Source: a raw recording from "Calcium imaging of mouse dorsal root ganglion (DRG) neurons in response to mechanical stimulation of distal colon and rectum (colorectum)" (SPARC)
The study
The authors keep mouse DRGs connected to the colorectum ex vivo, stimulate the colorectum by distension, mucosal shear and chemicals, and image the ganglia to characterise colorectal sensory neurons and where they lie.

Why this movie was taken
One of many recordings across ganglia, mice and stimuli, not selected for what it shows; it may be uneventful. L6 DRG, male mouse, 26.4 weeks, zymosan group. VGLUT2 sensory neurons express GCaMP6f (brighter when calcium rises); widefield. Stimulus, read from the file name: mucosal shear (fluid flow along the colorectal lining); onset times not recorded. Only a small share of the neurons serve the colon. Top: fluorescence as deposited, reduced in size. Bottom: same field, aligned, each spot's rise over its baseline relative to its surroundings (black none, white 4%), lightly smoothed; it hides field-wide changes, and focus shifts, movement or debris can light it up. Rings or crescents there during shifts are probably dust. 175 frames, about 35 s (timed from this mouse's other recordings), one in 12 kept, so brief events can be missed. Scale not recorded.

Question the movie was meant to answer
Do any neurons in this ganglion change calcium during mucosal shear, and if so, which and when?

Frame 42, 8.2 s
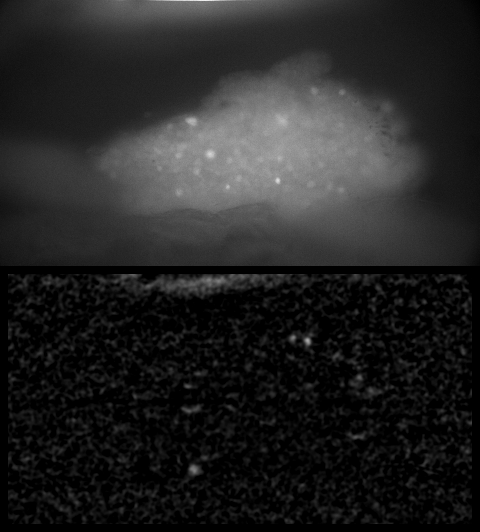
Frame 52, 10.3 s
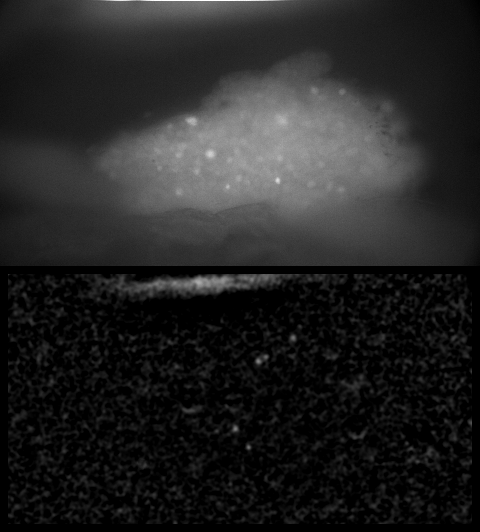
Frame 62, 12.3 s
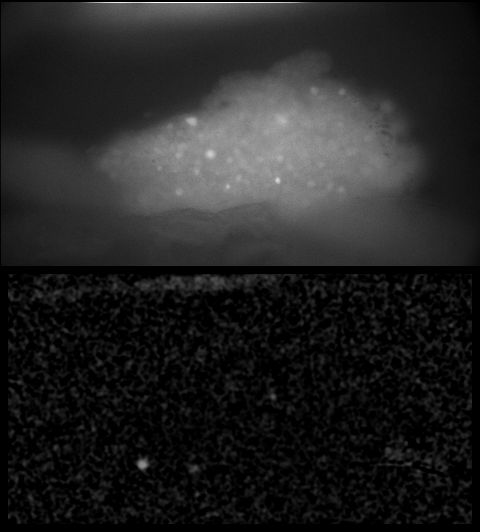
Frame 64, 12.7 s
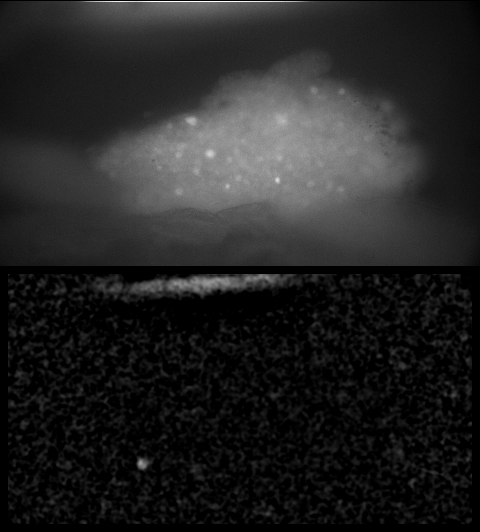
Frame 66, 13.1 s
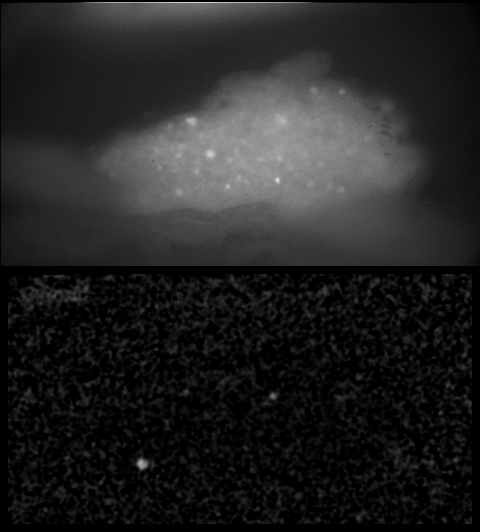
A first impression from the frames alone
Distension-sensitive neurons switch on together as the tissue starts to move. Seen: both upper neurons rise at 8.0-8.2 s, just after the first jitter at 7.8 s, and the soma by the specks rises weakly with them. All subside by about 11 s, although the edge tissue stays displaced. From the notes: the same three cells rise with each of four pressure steps in this mouse's distension recording. Inference: they are probably colonic afferents excited at flow onset, either by shear or by accompanying pressure, and they adapt or sense only the transient. This is the best stimulus-linked candidate in the movie, and it could show one set of afferents carrying both distension and flow signals.

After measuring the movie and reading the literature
Gut-stretch neurons fire briefly as movement begins
In one ganglion from one mouse, three nerve cells that respond to stretching of the colon brightened together just as the tissue began to move, and one or two of them did so in each of three other recordings of fluid flow, which looks like a start-of-flow response in an already described class of gut sensory neuron.

Sensory neurons serving the colon are a small minority in the L6 ganglion, so the question is whether the cells that light up as the tissue starts to move belong to it. They very probably do, but two tests that would prove the cause cannot be run: no valve, flow or pressure log is deposited, and I had no no-flow trial. Everything comes from one ganglion of one mouse.

In motion-corrected raw fluorescence, two neighbouring somata in the upper ganglion and one beside the dark specks rise at 8.0-8.2 s, just after the first jitter at 7.8 s, peaking at 5.5, 5.0 and 2.8%. None of 597 sham positions matches them, except one on the third cell. Removing measured shifts keeps the rise, though it takes about a third off the third cell.

The three rise together in 1 of 4 shear recordings. Counted singly, 7 of 12 cell-recordings pass, against 4 of 36 for other active cells; the same seven pass when onset is found automatically. Without the main movie the group effect remains (p=0.001 or less), carried by B and C; A alone does not pass. None of the three is active before onset in any of 6 movies. The link to distension does not depend on choosing cells from this movie: ranking spots by pressure-step locking in the two distension movies alone puts exactly C, A and B first.

Parts of the observation fail. C does not subside by 11 s. Only C follows every pressure step in both distension recordings; A and B do so in one, and follow mainly higher steps in the other. A fires off-onset in another shear recording, C loses significance there after motion regression, cell L starts before the movement, and the ganglion is noisy with spontaneous activity. Negatives in the two other focal planes are not clean.

The best explanation is a muscular-mucosal type response at flow onset. That jitter marks flow onset is inference. Whether shear or a pressure pulse at valve opening is the trigger is untested; I lean to a pressure or stretch component, because the cells are strongly pressure-sensitive.

The class is known. The lab's 2019 paper, the nearest I opened, and its 2021 paper describe neurons responding to both shear flow and distension, and nerve recordings established them earlier. The 2021 text gives no onset time course, and I found none in the 2019 passages. Two cells that stop while motion continues, yet respond through pressure steps, are a lead and no more. Full-rate traces aligned to valve and pressure logs would settle it.

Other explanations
(1) Motion or focus artefact, about 3% for A and B, higher (about 10%) for C. For: coincides with jitter; regression takes C from 1.42 to 0.99% here and removes its significance in Lyr1_1s; C lies beside specks. Against: shifts at most 0.55 px, shams flat, jitter continues after A and B stop, C is the strongest step-locked soma. (2) Chance overlap with spontaneous firing, about 8%. For: G, H, I fire in every kind of recording; A fires off-onset in Lyr1_1s; L leads the motion; 4 of 36 control tests pass. Against: joint p at most 0.001 without the main movie, automatic onsets agree, cells silent pre-onset. The earlier '0 of 86 other windows have all three cells up' is weak support, since only 1 of 4 onsets does. (3) Pure shear sensing without pressure, about 30% given a real response: not separable. (4) Mechanical tug on ganglion or nerve, about 5%: selectivity and silence during continued jitter argue against. (5) Altered responsiveness after an intervening distension, if 1s, 3d, 4s is run order: one trial each, untestable.

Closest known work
Nearest: PMC6513768 (Guo 2019; opened in parts): same preparation and stimuli, 791 neurons, 18.4% of L6 afferents muscular-mucosal; Fig 3C caption shows a typical response to shear flow. Same: L6 neurons answering both distension and flow by GCaMP6f. Left as new: only the time course at onset, A and B brief while motion persists, which I did not find in the passages read. PMC7991386 (opened; a check and earlier): same scheme, more spinal levels, no onset time course in text. PMC6288476 (review; opened by keyword): muscular/mucosal afferents are a known mouse pelvic class, ~25% of mechanosensitive pelvic afferents, found with stretch and mucosal stimulation. PMC3791392 (stretch-activated firing of rectal endings): seen in search only, not opened.

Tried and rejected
Could processing create it? The main measurements use the deposited-fluorescence panel, not the smoothed, contrast-scaled one. That panel is one frame in 12 with no averaging stated, reduced in size and 8-bit; 0.2 s sampling blurs order within 0.2 s and misses briefer events but cannot create a rise seen over many frames. Widefield mixes depths, so out-of-focus light could pool neighbours; A and B are 15 px apart with different peak times, so they are separate. The annulus ratio could turn a surround drop into a rise; shams argue against. Also tried: top-edge brightness as a stimulus clock (too noisy); fixed 5-8 s timer (best time varies by recording); shared onset across all active cells (rejected, p=0.78). Onset by hand versus automatic: 40/33/32/30 versus 40/30/31/31; Lyr2_3s had early jitter and is the weakest. Lyr0 and Lyr2 are apparently other focal planes (image correlation 0.94-0.95 against 0.99), so negatives there are not clean. In the blind distension map, lower-ranked spots are near noise (19 peaks in the sign-reversed map), and small onset effects at (248,103), (402,159) and (183,140) were not pursued.

